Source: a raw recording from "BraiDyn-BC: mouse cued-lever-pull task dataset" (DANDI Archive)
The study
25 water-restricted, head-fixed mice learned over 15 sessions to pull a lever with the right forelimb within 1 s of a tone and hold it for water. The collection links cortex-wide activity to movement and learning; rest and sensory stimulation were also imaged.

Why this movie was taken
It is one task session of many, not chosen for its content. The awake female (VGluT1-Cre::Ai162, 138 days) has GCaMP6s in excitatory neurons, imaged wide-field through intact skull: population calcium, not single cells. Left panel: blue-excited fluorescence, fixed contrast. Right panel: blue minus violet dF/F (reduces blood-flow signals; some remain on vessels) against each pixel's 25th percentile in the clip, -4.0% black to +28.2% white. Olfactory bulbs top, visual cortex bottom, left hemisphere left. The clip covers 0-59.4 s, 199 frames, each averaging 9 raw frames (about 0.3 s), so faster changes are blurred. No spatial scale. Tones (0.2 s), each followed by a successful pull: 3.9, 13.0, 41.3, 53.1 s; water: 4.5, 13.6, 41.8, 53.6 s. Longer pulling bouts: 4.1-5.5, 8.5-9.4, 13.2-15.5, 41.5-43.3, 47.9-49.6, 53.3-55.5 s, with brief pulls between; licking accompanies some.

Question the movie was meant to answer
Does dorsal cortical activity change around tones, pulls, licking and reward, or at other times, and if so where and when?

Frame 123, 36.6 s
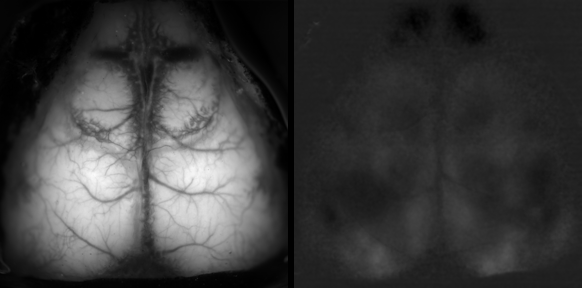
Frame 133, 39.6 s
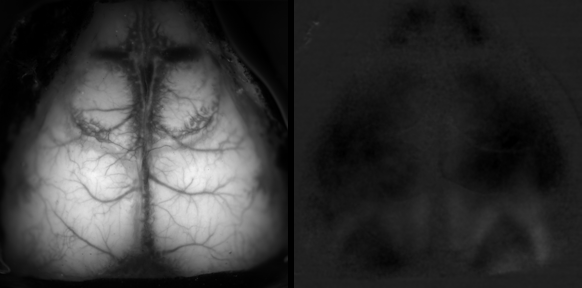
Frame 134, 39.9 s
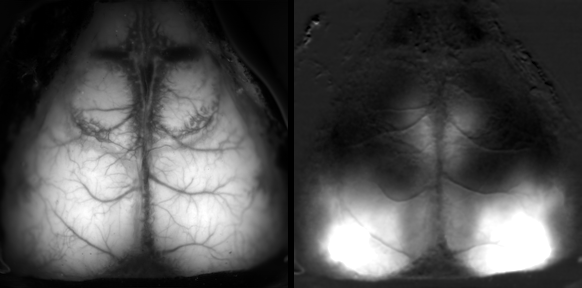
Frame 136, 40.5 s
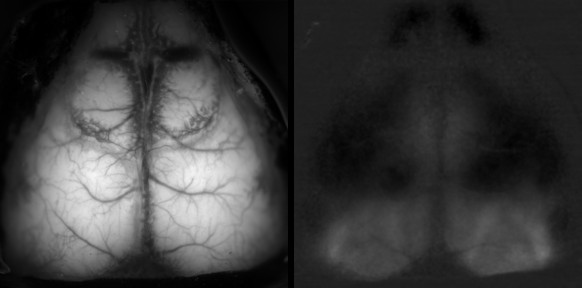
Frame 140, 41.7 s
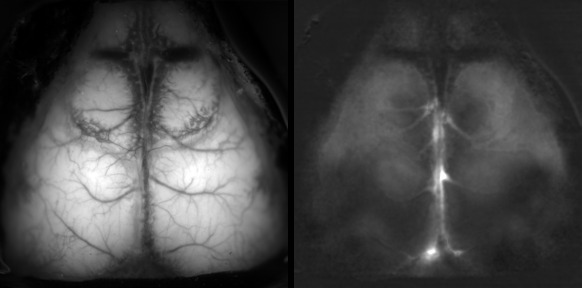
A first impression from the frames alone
V1 core flips from silent, with active neighbours, to among the strongest activity and back. Seen: at 39.0 s activity outlines a dark right triangle and a fainter left one, still visible at 39.6 s. At 39.9 s that dark territory lies within the saturated burst, and by 40.5 s the lateral surround is again brighter than the core. Inference: ring and core may be separately controlled, with the core suppressed or deprived of input (for example by eye closure) and then rebounding or receiving a sudden visual volley. A dark V1 beside active neighbours also occurs at 28.8 s without a burst, so the ring alone does not predict it.

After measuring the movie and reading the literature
Visual rim lights up before a whole-area flash
In a still mouse, tissue around a patch of visual cortex brightened for about a second while the patch brightened less, and then a brief flash filled the visual cortex; in this animal's other two recordings only 1 of 19 such flashes followed a comparable rim, so the rim is not a regular lead-in to the flash.

What could not be tested comes first: there is no retinotopic map, native-rate signal or eye video here, so neither the identity of the "core" nor any cause is established.

What is seen is one event. At 38.7-39.3 s, while the mouse is nearly still, cortex around a right posterior triangle, with midline and medial frontal cortex, becomes active. The rim reaches 12-13% laterally and posteriorly while the triangle reaches 4%. The rim-core difference, 6.9%, is the clip maximum, 5.5 SD above its mean; it survives a median baseline, simple frame differencing and use of blue fluorescence alone. Subtraction and scaling therefore did not make it. Averaging to 0.3 s could hide the order of events within a frame.

"Silent" is wrong. The triangle rises with the rim and is above its own median at the peak. It is low only at 39.3-39.6 s, when the rim has largely faded. The "flip" is better read as a rim-weighted event that fades, followed by a bilateral visual burst at 39.9 s in which core and rim rise together. At 40.5 s their means are equal, with one brighter lateral spot.

Does the rim lead to the burst? In the same mouse's two other movies, 1 of 19 bursts followed a comparable rim, where 1.5 were expected. Other bursts thus start without the contrast, the reader's own refutation criterion. The clean dark-core rim at 54.6-55.5 s on day 1 had no burst for 4.5 s. Against my reading, a looser moving detector found rims before 12 of 19 bursts where 8.8 were expected (p about 0.07; 0.042 at the strictest of three burst thresholds, uncorrected over 18 settings), and at a firmer level 5 of 19 against 4.2. The main clip's own sequence is unlikely by chance alone (p 0.04-0.06) but is n = 1. A strict sequence is excluded; a weak association is not.

The rim image recurs in one of five other movies, from the same mouse, with one clean and two mixed cases; none of three other mice shows an equally clear one. The triangle may be only part of V1, because the bright posterior strip lies within the territory that bursts; that is inference.

For the burst, visual input, eye movement and spontaneous drive all remain open. Epileptiform activity is less likely: the authors report none, and published events are mostly antero-lateral.

The nearest paper opened reports that ongoing activity is least bilateral in monocular V1. Partial departure of V1 from shared fluctuations is thus known; what is left is the rim image, in one mouse.

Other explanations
Rivals 2 and 3 can hold together with the best explanation.
1. Core suppressed or deprived, then rebounding (first reader): about 8%. For: order of events here; weak excess at one loose setting. Against: core above its median during the rim's peak; 1 of 19 other bursts preceded.
2. Blink, eye movement or light change driving the 39.9 s burst: about 30%. For: confined mainly to visual cortex, bilateral, fast. Untestable here, no eye video.
3. Retinotopic patch: triangle is a sub-region of V1: about 50%. For: posterior strip inside burst territory, asymmetry. Against: none measured; no map.
4. Epileptiform burst: 5-10%. For: large, brief, bilateral. Against: authors report no aberrant short, large events (Fig. S2a,b); published ones are mostly antero-lateral (PMC5604087). Width not measurable at 0.3 s.
5. Projection, averaging or display: about 3% for the contrast (blue-only and baseline-independent). Averaging 9 raw frames can hide faster order and true width; clipping hides core-rim differences in corrected frame 134; out-of-focus light may account for part of the core's rise; a 59 s excerpt gives n = 1.

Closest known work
Nearest: PMC6510533 (opened, passages): ongoing fluctuations in awake mice are largely bilateral, least so in monocular V1. Same: spontaneous wide-field activity in which part of V1 departs from the rest. Differs: concerns left-right correlation, no dark core inside an active rim. Left as new: the rim image itself, in one mouse.
PMC5604087 (opened, passages): brief, large, bilateral epileptiform events in GCaMP6 lines, mostly antero-lateral, occasionally visual. Differs: location, genotype, no rim.
PMC5550430 (opened, passages): drug-induced interictal events and seizures start in V1 and matching sites in higher areas. Differs: induced, V1 active from the start.
PMC5883328 (abstract only): arousal effects depend on sensory area.
None found with the same pattern; title/abstract searches only.

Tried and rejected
Haemodynamic subtraction as cause: pattern is in blue alone. Baseline choice as cause: contrast survives median baseline and frame differencing. Whole-frame drift: at most 0.04 px. Spatial template: other matches at most 0.71, dominated by broad gradients, not a clean detector. ICA without the event: no separate clear right rim component. Undershoot mask filled most of its box; overlap fractions discarded. Automatic ring search also picked dark patches and edges, so recurrence was judged by eye and its burst statistics are weak evidence either way. First burst list gave main-clip p = 0.073 with 3 events, others 0.87 and 0.39. My earlier wording that the rim and flash are "unrelated" is dropped: 19 bursts cannot show that.

